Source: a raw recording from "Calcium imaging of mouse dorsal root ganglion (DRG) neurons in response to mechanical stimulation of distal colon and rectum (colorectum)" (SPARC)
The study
The authors keep ganglia connected to the distal colon and rectum (colorectum) ex vivo in 32–34°C Krebs solution, stimulate the colorectum mechanically and then chemically, and map which sensory neurons respond and where.

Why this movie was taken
It is one of many recordings made to characterise colorectal afferents. It shows the L6 ganglion of a male mouse, 25.8 weeks, zymosan group (treatment details not given). VGLUT2 sensory neurons express GCaMP6f, brighter when calcium rises. The stimulus, read from the file name, is probably graded distension (15 to 60 mmHg); onset times are not recorded. The meaning of "Lyr0" is not explained. Widefield; 175 frames over about 35 s (timed from this mouse's other recordings), one in 12 of 2100 kept, so brief events can be missed. Scale unknown. Top: fluorescence, reduced in size. Bottom: same field, aligned, each spot's rise over baseline relative to its surroundings (black none, white 6%), lightly smoothed; it hides field-wide changes, and movement, focus shifts or debris can light it up. Rings or crescents there when tissue shifts are probably dust. Only a small share of neurons serve the colon.

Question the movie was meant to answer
Do any neurons in this ganglion change calcium during the recording, and if so which, where and when?

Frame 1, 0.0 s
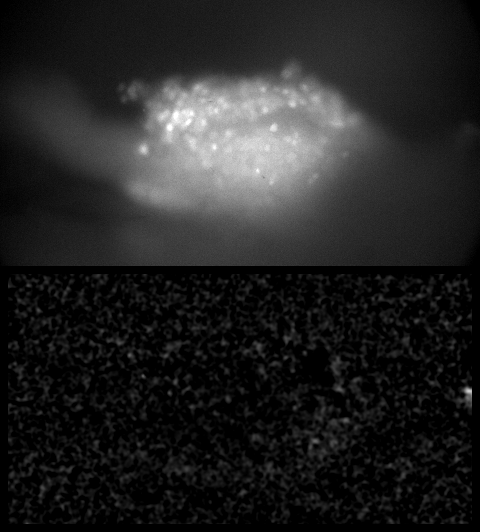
This L6 ganglion holds the cell bodies of sensory neurons, each with one axon that splits toward the periphery and the spinal cord. The cell bodies crowd the ganglion's upper part as round, bright profiles, and pale nerve or root tissue tapers away at both ends. In colorectal afferents generally, stretch of the gut wall opens mechanically gated channels at the endings. The resulting spikes can invade the soma and open voltage-gated calcium channels, and GCaMP6f reports the calcium entry as a rise lasting from a fraction of a second to seconds. Distension, if that is the stimulus, should therefore pick out a few scattered cells, because most neurons here serve other targets.

The ganglion looks quiet at the start. Differences in resting brightness probably reflect GCaMP6f expression, depth and focus as well as resting calcium, so the brightest cells are not necessarily active. The rise-over-baseline map shows mostly noise, with weak, diffuse patches on the ganglion's right shoulder and lower flank that do not outline a soma. An empty area beside the shoulder lies below its baseline, perhaps from slight tissue displacement or a cell that brightens later. The strongest spot lies well outside the ganglion, over a faint object, so it is probably not a neuron responding.

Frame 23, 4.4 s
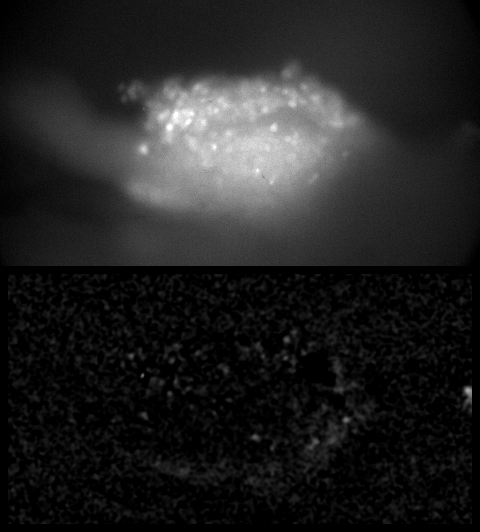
One small source low in the ganglion probably takes up calcium in brief, repeated bouts, while no other cell shows a response over these 4.4 s. It is clear by 2.0 s, peaks near 2.8 s, is weak by 3.6–4.2 s and is rising again at 4.4 s. A short burst of spikes letting calcium into one soma, followed by clearance, would give this course. The spot coincides with a tiny bright point beside a dark speck. However, the ganglion's position and focus hold steady throughout, and the speck lies next to the point without covering it, so movement past dust explains the rise poorly. It may be a small or partly hidden soma, and with no sign of a stimulus yet the activity could be spontaneous.

Several soma-sized points along the upper margin and in the crowded left group have been faintly above baseline since 0.8 s. They hold steady together instead of rising and decaying individually, which fits a small focus offset better than separate spike bursts. The right shoulder, its below-baseline neighbour, the lower flank and the object outside the ganglion also persist, so none of them behaves like a transient.

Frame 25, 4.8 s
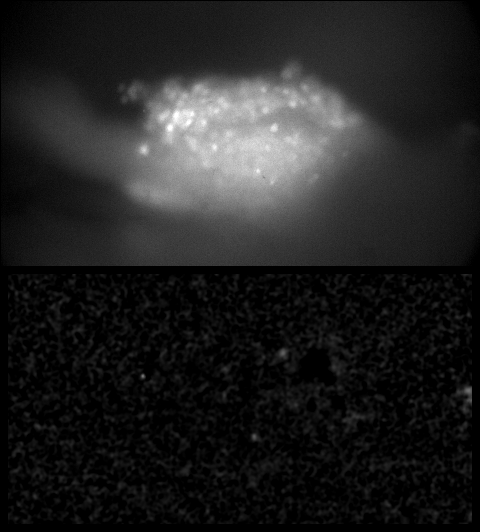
One neuron in the crowded upper margin, toward the right shoulder, probably starts a brief calcium response. A soma-sized spot jumps by about 4% at 4.6 s, before the tissue has moved appreciably, and is still present at 4.8 s while the faint points around it fade. A sudden local rise that outlasts its neighbours' fall is what a few spikes letting calcium into a single soma would produce. It is small and spans only two sampled frames, so its decay is needed to confirm it.

The other upper-margin points, the left group and the lower flank all weaken together between 4.6 and 4.8 s. Separate neurons would rarely clear calcium in such unison, so this marks the start of a small focus or tissue shift.

The spot low in the ganglion began brightening again by 4.4 s, while the tissue was still steady, and remains visible throughout this interval. Repeated short bouts of calcium entry therefore explain it better than movement past the dark speck.

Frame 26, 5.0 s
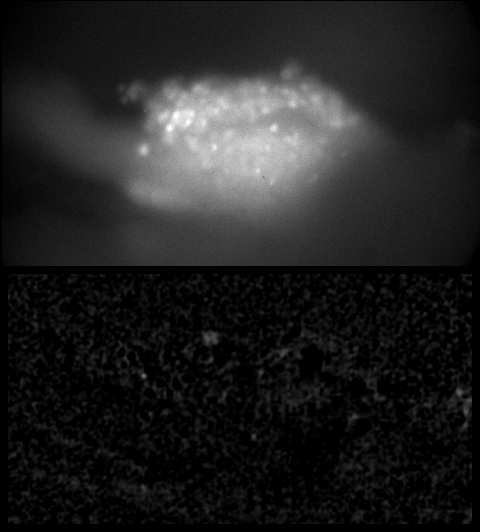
The ganglion appears to shift or change focus over this 0.2 s, and no further neuron shows a convincing calcium response yet. In the crowded left group, several somata now fall below baseline with faint rims around them, the pattern expected when bright cell bodies blur or slide. Calcium entry would instead fill a soma.

The upper-margin neuron that began to respond at 4.6 s is fading and its spot is smeared into a weak streak. Its rise came before this shift, so the fall probably includes calcium clearance after a few spikes, while the smearing, like the narrowing of the below-baseline area beside it, is movement.

A new patch, at least soma-sized, appears at the upper edge left of centre. It could be a neuron at the rim taking up calcium, but it is grainy, present in only one sampled frame, and lies where a bright edge meets dark bath. A slight shift there would produce the same rise, so only persistence followed by its own decay would support a response.

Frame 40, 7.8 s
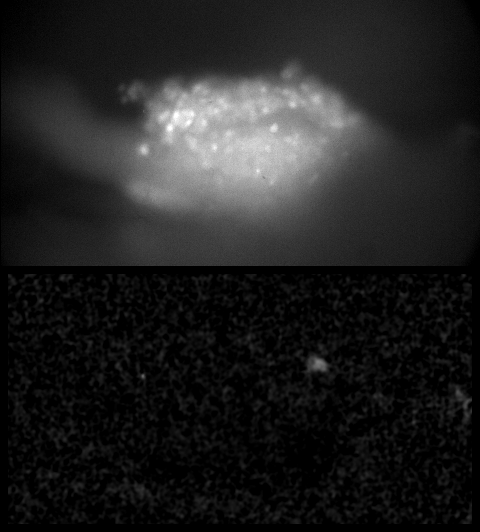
Two neurons now appear to take up calcium, with different time courses. The patch at the upper edge left of centre becomes compact and soma-sized, peaks by 5.4–5.6 s, fades in place through 6.8 s and is gone by 7.4 s. Fast entry followed by slower clearance suits a short spike burst, so the patch at 5.0 s was probably the start of a response, not an edge shift.

A second cell, toward the right shoulder, appears at 5.2–5.4 s, enlarges by 6.0 s and holds its level to 7.8 s. It partly fills the formerly below-baseline area, which was therefore probably this neuron before it brightened. The plateau suggests continued firing or slow clearance. The left group's rims fade while this signal stays, which weighs against movement, though a lasting displacement remains possible. A small spot touching this cell, toward the ganglion's centre, rises weakly near 6.0 s and again near 7.8 s, possibly a third soma firing a few spikes.

The near-coincident onsets and tissue shift may reflect distension, but stimulus timing is unknown. The low spot flashes again near 6.0 s while the tissue is steady, as expected of a cell firing on its own schedule.

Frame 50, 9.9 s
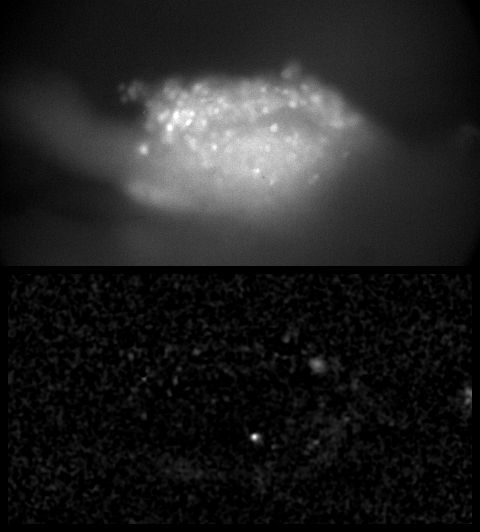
The neuron toward the right shoulder keeps its calcium raised for almost all of these 2.1 s, dipping slightly at 9.9 s. This implies that continued firing balances clearance, or that clearance is very slow. The spot touching it rises again near 8.6–9.3 s, to about 3%, and fades by 9.7 s while the tissue is still, so a second soma there probably fires a short burst.

At 9.9 s the upper-margin points, left group and right flank reappear faintly together, so the tissue has shifted back after about 4.9 s in its displaced position. Published recordings with this preparation used 5 s pressure steps (PMC6513768), so this was probably the first distension step. In the earlier rest position the shoulder cell lay below baseline, yet now it remains bright and rounder. That is stronger evidence for a calcium rise than for the lasting displacement I left open.

The low spot is faint by 8.4–8.9 s, grows at 9.3 s and is the strongest signal by 9.5–9.9 s. Its build-up begins before the tissue moves, which again fits repeated calcium entry into a small or partly hidden soma.

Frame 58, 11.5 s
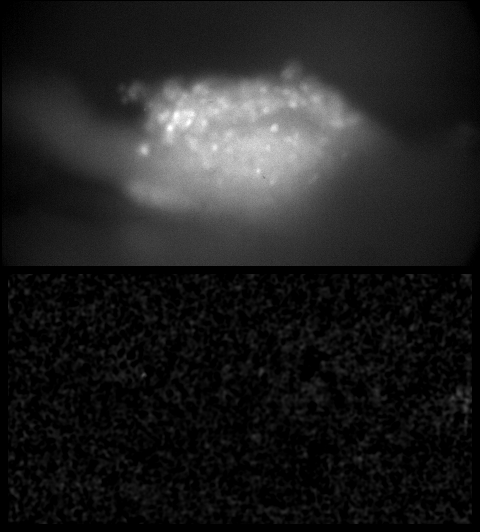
The neuron toward the right shoulder probably stops firing and clears its calcium. Its signal shrinks by 10.1 s, is nearly gone by 10.5 s, and a dark, soma-sized area replaces it through 11.3 s while the neighbouring streak and right flank persist. The tissue returned within one sampled frame at about 9.9 s, but this cell takes roughly 1 s to fall, so clearance explains the decline better than movement. It also argues against the very slow clearance I considered: sustained spiking more likely held the plateau, and the drive probably ended when the tissue moved back. The dark area probably marks this cell at rest, below a baseline raised by its own activity.

The low spot also decays in place, weakening from 10.1 to 10.5 s and lingering faintly to 11.3 s. This smooth decay strengthens the case for a small active soma. Because its earlier flashes came before and during the first displacement, it probably fires independently of the shoulder cell's drive.

At 11.5 s the streak, flank and outside object weaken or blur together, indicating a new tissue or focus shift, not calcium clearance.

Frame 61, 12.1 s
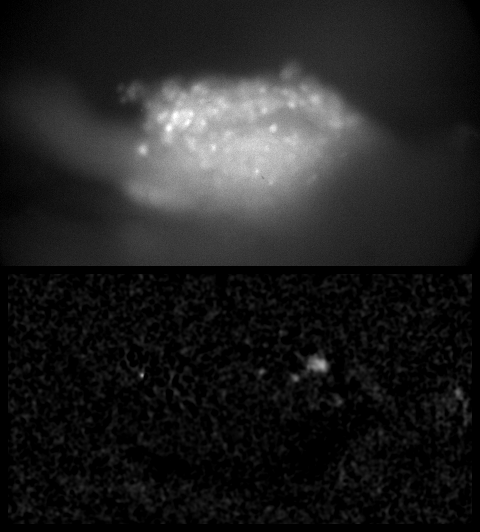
The neuron toward the right shoulder probably starts a second bout of firing, letting calcium back into its soma. Its signal reappears at 11.7 s in the area that was dark at 11.5 s, then widens and strengthens through 12.1 s. That supports the dark area having been this cell at rest. Stepwise growth over 0.4 s suits calcium building up over several spikes, and the uneven, broad outline could be a blurred soma or two touching cells.

A smaller neighbour, on the side toward the ganglion's centre, goes from a streak at 11.9 s to a compact spot at 12.1 s. It may be a second responder, but it needs to persist.

The tissue also moves: fine rims appear around the left group's somata and the lower right flank drops below baseline. Because the rims do not grow with the shoulder signal, movement alone explains it poorly. Both bouts follow a shift, however, so either distension both tugs the ganglion and drives this cell, or displacement inflates its signal.

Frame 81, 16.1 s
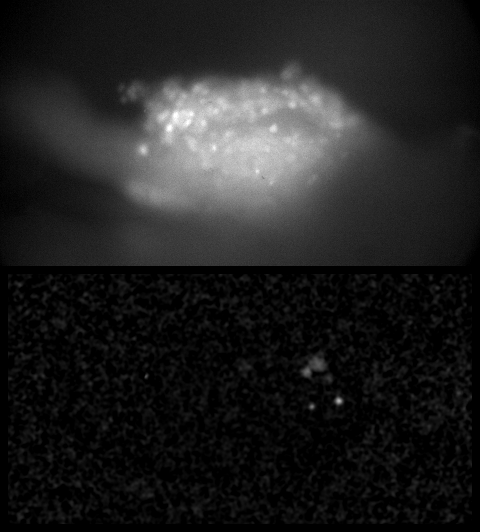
Two neurons low on the right flank now give the clearest calcium responses so far. Both are barely hinted at 12.1 s and appear as compact, round spots by 12.7 s. The stronger one builds to a maximum near 13.5–14.9 s, then slowly declines, while the weaker one stays low and fairly steady. They hold position as the surrounding below-baseline flank recovers by 16.1 s, so calcium entry explains them better than movement. The near-shared onset suggests a common drive, perhaps distension, with the stronger cell probably firing more or being in better focus.

The shoulder neuron dims gradually from 12.7 to 16.1 s while the tissue holds its new position, as expected if its firing adapts and pumps and buffers overtake calcium entry.

The possible neighbour from 12.1 s peaks near 12.3–12.9 s and has faded by 13.7 s, with one smaller rise near 14.1 s, so it is probably a separate soma that fires a short burst. The spot touching the shoulder cell rises and decays three times, near 13.5, 14.7 and 16.1 s, each by a few percent. The flank cells and the tissue do not change with it, so brief spike bursts explain it better than small shifts.

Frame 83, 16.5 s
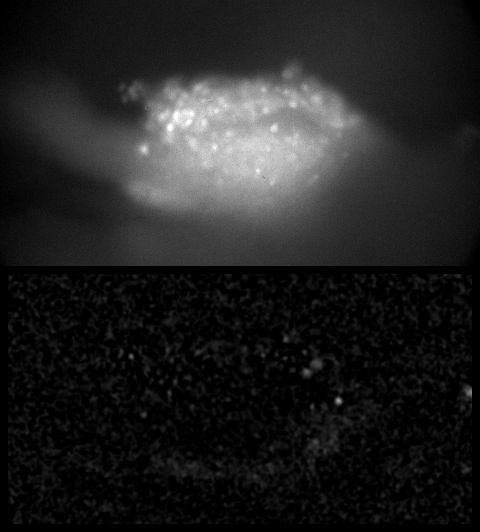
The ganglion shifts back toward its earlier position, about 4.9 s after the shift near 11.5 s, and the responding neurons keep their calcium raised while beginning to fall. By 16.5 s faint points in the left group and upper margin, the diffuse lower flank and the object outside the ganglion have all reappeared together. They were hinted at by 16.3 s, and the pattern resembles that before 5 s and at 9.9 s. Such unison fits tissue returning to rest, not many neurons firing. The displaced periods have now twice lasted about as long as a 5 s pressure step.

The stronger flank cell stays round and in place, so displacement alone cannot explain its signal; calcium that has not yet cleared probably sustains it. Its weaker partner dims by about a third from 16.3 to 16.5 s, a similar share to the stronger cell, so the pair fades together even though the weaker one is now hard to see against the flank haze.

The shoulder neuron shrinks and dims, continuing its decline, perhaps exaggerated by movement. The spot touching it holds its level, which favours a separate active soma.

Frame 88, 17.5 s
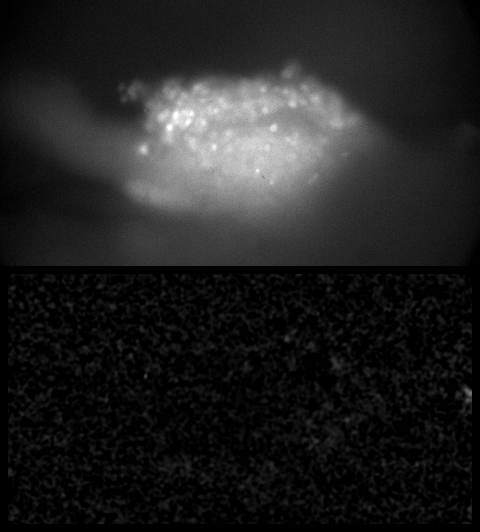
The clearest neurons all lose their signal over about 1 s, probably because a shared drive, such as distension, ended when the tissue returned near 16.3 s. The stronger low-flank neuron dims by 16.7 s and is hard to see by 17.1 s, after declining slowly for about two seconds. The shoulder neuron and the spot touching it fade over the same period. The tissue made its main move within about two sampled frames, but these signals keep falling for several more, so calcium clearance contributes, and GCaMP6f can report falls this fast. The ganglion also drifts slowly meanwhile: the left group and upper-margin points weaken and the streak beside the shoulder returns, much as near 10.5 s. The exact clearance rates are therefore unreliable.

The flank neuron's earlier rise still looks like calcium entry, because it was nearly absent in similar tissue positions before 12 s. The touching spot's separate bursts before this interval likewise mark it as its own soma.

By 17.5 s the shoulder cell's site is again below baseline, the flank haze has faded, and no neuron shows a convincing response.

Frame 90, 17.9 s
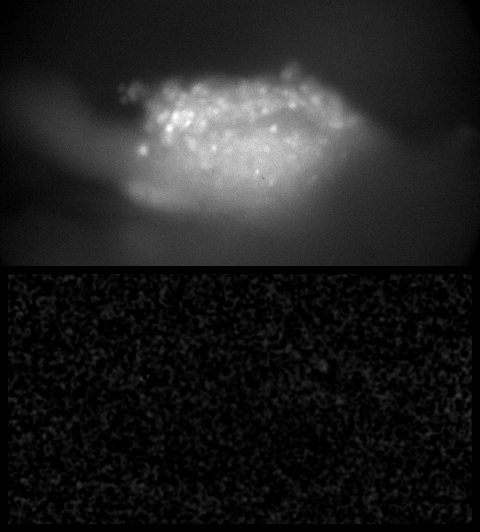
The shoulder neuron may be starting a third calcium rise as the ganglion shifts again. Its site is clearly below baseline at 17.7 s. By 17.9 s a faint, compact spot partly fills it, while the neighbouring streak and the object outside the ganglion disappear. The ganglion also softens, and the bright somata of the left group blur together, so focus has changed at the same moment and one faint sample cannot yet be read as calcium entry.

This shift follows those near 5.0 and 11.5 s by equal steps of about 6.5 s. Each earlier displacement began abruptly, lasted about 4.9 s and ended abruptly, with about 1.6 s at rest before the next. That square pattern suits valve-controlled pressure steps, which last 5 s in published recordings with this preparation (PMC6513768), better than gut contractions. Distension would then both tug the ganglion and excite stretch-sensitive afferents, although no pressure record confirms it.

The low-flank neurons show no clear rise yet, and their haze faded by 17.7 s. A rise there on this step would need separating from movement too.

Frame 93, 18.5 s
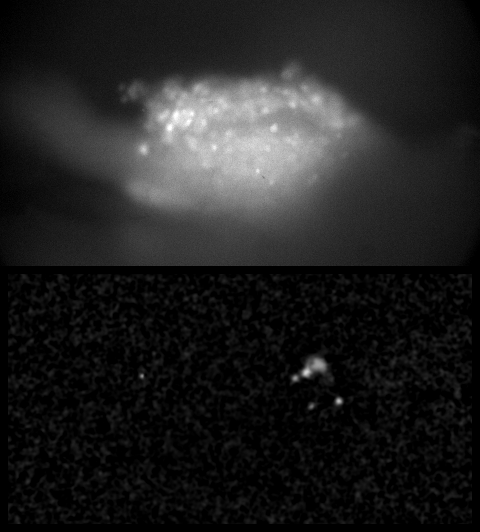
A small cluster of sensory neurons on the right side now takes up calcium nearly together. The shoulder neuron, the two spots trailing from it toward the ganglion's centre and the stronger low-flank neuron are all raised by 18.1 s; the weaker flank cell becomes clear by 18.3 s. The shoulder cell then nearly levels off, while the touching spot overtakes it by 18.5 s and the flank cells keep building. Such different climbs suit separate somata firing at different rates.

The left group and upper margin show no matching rims, so movement does not account for these rises. The shoulder cell's crescent-like outline may still include some displacement. The outer trailing spot matches the neighbour that flashed near 12.1 s, making it a likelier responder.

The same cells responded about 6.5 s ago, after the previous abrupt tissue shift. A repeating shared drive, most simply another pressure step, would recruit them again. A tiny point at the ganglion's left edge is smaller than a soma and probably debris.

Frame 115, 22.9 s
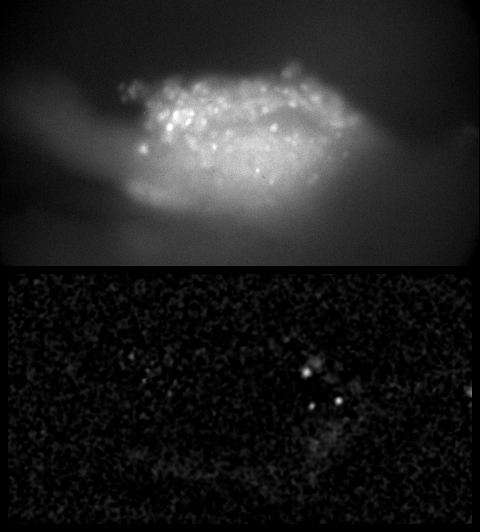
The right-sided neurons now follow separate calcium time courses, which supports several responding somata rather than one moving structure. The outer trailing cell fades by 19.9 s, as expected after a brief burst. The cell touching the shoulder neuron peaks near 19.1–19.7 s at about 12%, falls to roughly a third of that by 21.1–21.3 s, then rises again by 21.5 s and reaches a second peak near 22.5 s. It therefore fires in bouts within one sustained response instead of simply adapting. The stronger low-flank neuron peaks near 19.9–20.9 s and stays high, which suggests steadier firing. Little else in the ganglion changes until after 22.1 s, so these differences are hard to blame on movement.

The shoulder neuron dims gradually. Its further shrinkage at 22.9 s coincides with the lower-flank haze and outside object reappearing, much as at 9.9 and 16.5 s, so the ganglion is returning to rest after about 4.9 s displaced. Both flank cells and the touching cell survive this shift, which again separates their calcium from the movement. The repeated duration suits a third pressure step, though no pressure record confirms it.

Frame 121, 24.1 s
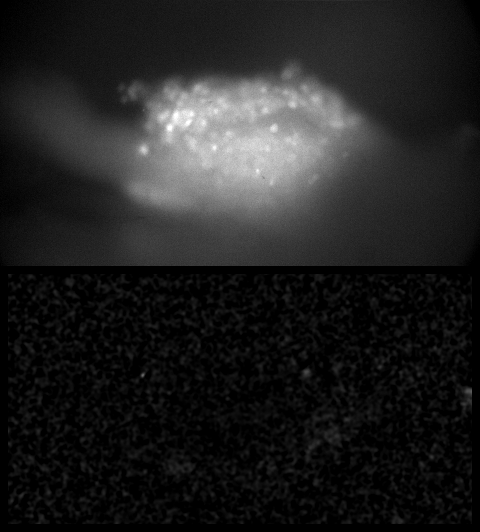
The right-sided neurons lose their calcium signals one after another, as expected if the drive that raised them near 18.1 s has ended and each soma is clearing calcium. The shoulder neuron and the weaker low-flank cell are nearly gone by 23.5 s. The stronger flank cell drops steeply from 22.9 to 23.5 s and is only a faint trace by 23.7 s. The cell touching the shoulder neuron fades more gradually and is still faintly raised at 24.1 s. It therefore outlasts the stronger flank cell, perhaps because it fired a late bout near 22.5 s.

These unequal falls suit separate somata with different firing or clearance, and strengthen the touching cell as an independent responder. Movement probably still contributes: left-group points rise and fade around 23.1–23.5 s, and so steep a drop may be partly loss of focus. Similar collective falls came near 10.5 and 17 s, each just after the ganglion returned to rest, which fits release of successive pressure steps.

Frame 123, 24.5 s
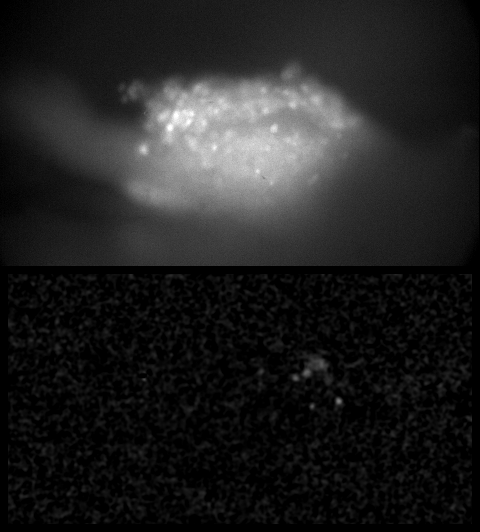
The same right-sided sensory neurons take up calcium again, about 6.4 s after their rise near 18.1 s. At 24.3 s only the cell touching the shoulder neuron is faintly raised, so it never fully cleared. By 24.5 s it has brightened, and the shoulder neuron, outer trailing cell and both low-flank neurons have joined it within one sampled step of 0.2 s. Recruitment of the same cells supports a shared drive, probably a fourth pressure step; the outer trailing cell's return makes it a more secure responder.

The lower-flank haze and outside object fade over the same 0.4 s, so the tissue shifts too and may sharpen the apparent synchrony. The compact flank and trailing somata fill in without rims in the left group, which favours calcium entry; the broad, diffuse shoulder signal is less certain. Near 12 s the stronger flank cell took over a second to climb after a start close to the shoulder neuron's, whereas it now rises at once with the others, perhaps because the drive is stronger. A faint spot farther toward the ganglion's centre needs to persist.

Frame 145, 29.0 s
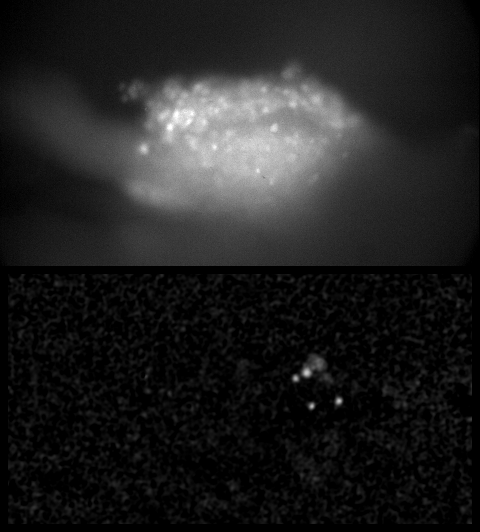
The same right-sided sensory neurons reach a strong, sustained response and then decline at different rates, as expected if a shared drive excites afferents that adapt differently. All have brightened sharply by 25.3 s. The cell touching the shoulder neuron rises most, reaching the top of the map's range (at least 6%) through 25.9 s, then fades to a moderate level by 29.0 s. Strong early firing that slows would give this course, though calcium clearance also contributes.

The stronger low-flank neuron holds until about 28.2 s before dimming, while its weaker partner barely changes and nearly matches it by 29.0 s. The outer trailing cell also stays raised, so the brief burst near 18–20 s is not its only mode of firing. These compact signals stay in place without left-group rims, so movement explains them poorly.

The shoulder signal dims slowly and remains broad, so it may come from a blurred soma or several overlapping ones. The faint spot toward the ganglion's centre was gone by 25.3 s and is not a supported responder.

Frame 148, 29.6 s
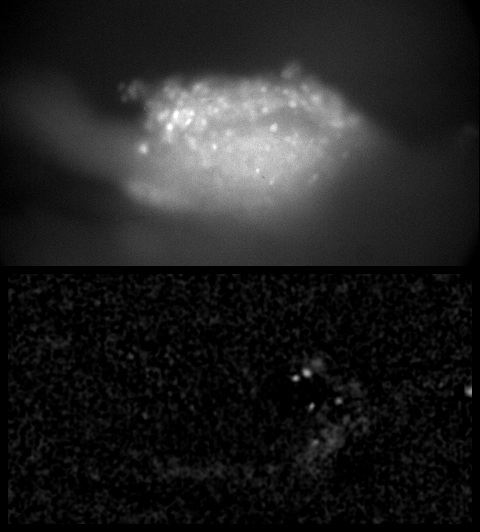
The ganglion begins to return to its rest position, about 4.9 s after the shift near 24.5 s, while four of the right-sided sensory neurons keep their calcium raised. From 29.4 s a diffuse band builds along the right and lower flank, extending along the ganglion's lower edge by 29.6 s, and the object outside the ganglion reappears. The band follows the tissue margin without outlining somata and was present from the start of the movie, so it marks the resting position, as near 9.9, 16.5 and 22.9 s. If distension displaces the ganglion, a fourth step is ending here.

The outer trailing cell barely changes and the touching cell dims only modestly, so continued firing or slow clearance probably sustains them. The outer trailing cell had already faded by this phase of the previous cycle, which suggests more prolonged drive this time.

Both low-flank neurons dim, the one nearer the ganglion's edge more, and the inner one narrows. The shoulder signal shrinks to a faint patch. Slowing spikes with calcium clearance could explain these falls, but they quicken as the tissue moves, so they cannot be read as clearance rates.

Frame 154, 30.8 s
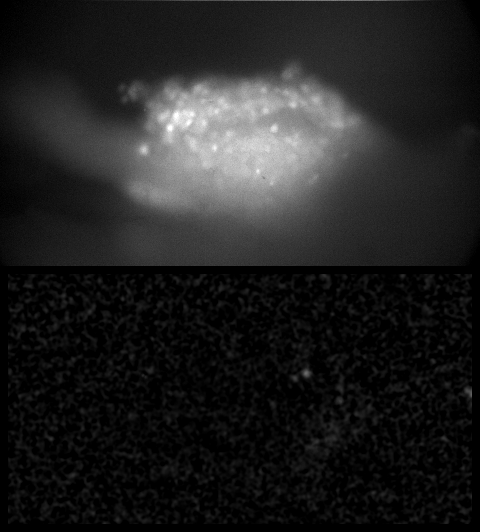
The right-sided sensory neurons mostly stop responding over this 1.2 s, probably because the shared drive has ended and each soma is pumping out or buffering its calcium. They finish in order. The shoulder signal and the inner low-flank neuron are nearly gone by 30.0–30.2 s, while the outer trailing cell stays clear to 30.2 s and then drops to a faint trace. The flank neuron nearer the ganglion's edge fades but remains just visible, and the cell touching the shoulder neuron dims least.

The touching cell also outlasted the others near 24 s, so it probably keeps firing longer or clears calcium more slowly. The staggered losses fit separate somata better than one displacement.

The lower-flank band is strongest near 29.8 s and then weakens, yet the neurons do not recover as it fades. That favours a real calcium decline, though tissue movement still makes the rates unreliable. Four displaced periods have now passed, matching the four pressures of the published protocol (15, 30, 45 and 60 mmHg; PMC6513768), so the series may be complete.

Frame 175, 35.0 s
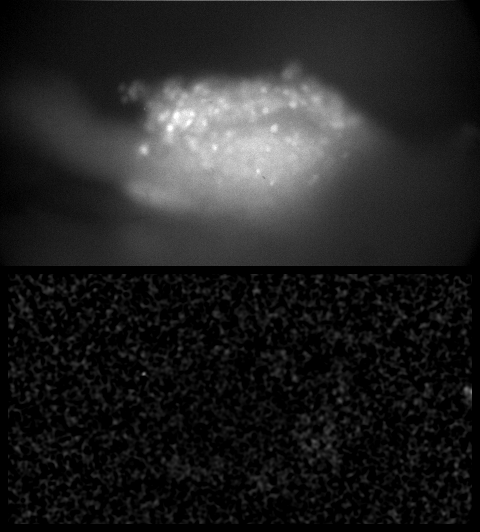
No fifth shared response develops, as expected if the four-step series has ended, and the right-sided sensory neurons mostly fall quiet. The touching cell dims at 31.4 s beside a faint outer trailing cell; both are nearly gone by 32.2 s. The flank neuron nearer the ganglion's edge strengthens slightly near 32.0 s and then stays faintly visible as a compact spot to about 34.6 s. Slow clearance or a few spikes could keep it raised, though leftover displacement is possible.

From about 31.2 to 32.8 s the tissue drifts into nearly the same state as during the third response, yet the shoulder site stays dark and no cluster lights up. Tissue position alone therefore does not produce these signals, which supports calcium entry in the earlier episodes. The ganglion moves back abruptly at 33.0 s, outside the step timing, and the lower-flank band returns without any neuron responding.

The upper-margin neuron near the shoulder that flashed at 4.6 s jumps again at 34.4 s, by about 5–6%, and is fading by 35.0 s while the tissue is steady. The repeat at the same site makes it a probable neuron firing on its own, not in step with the shared drive.

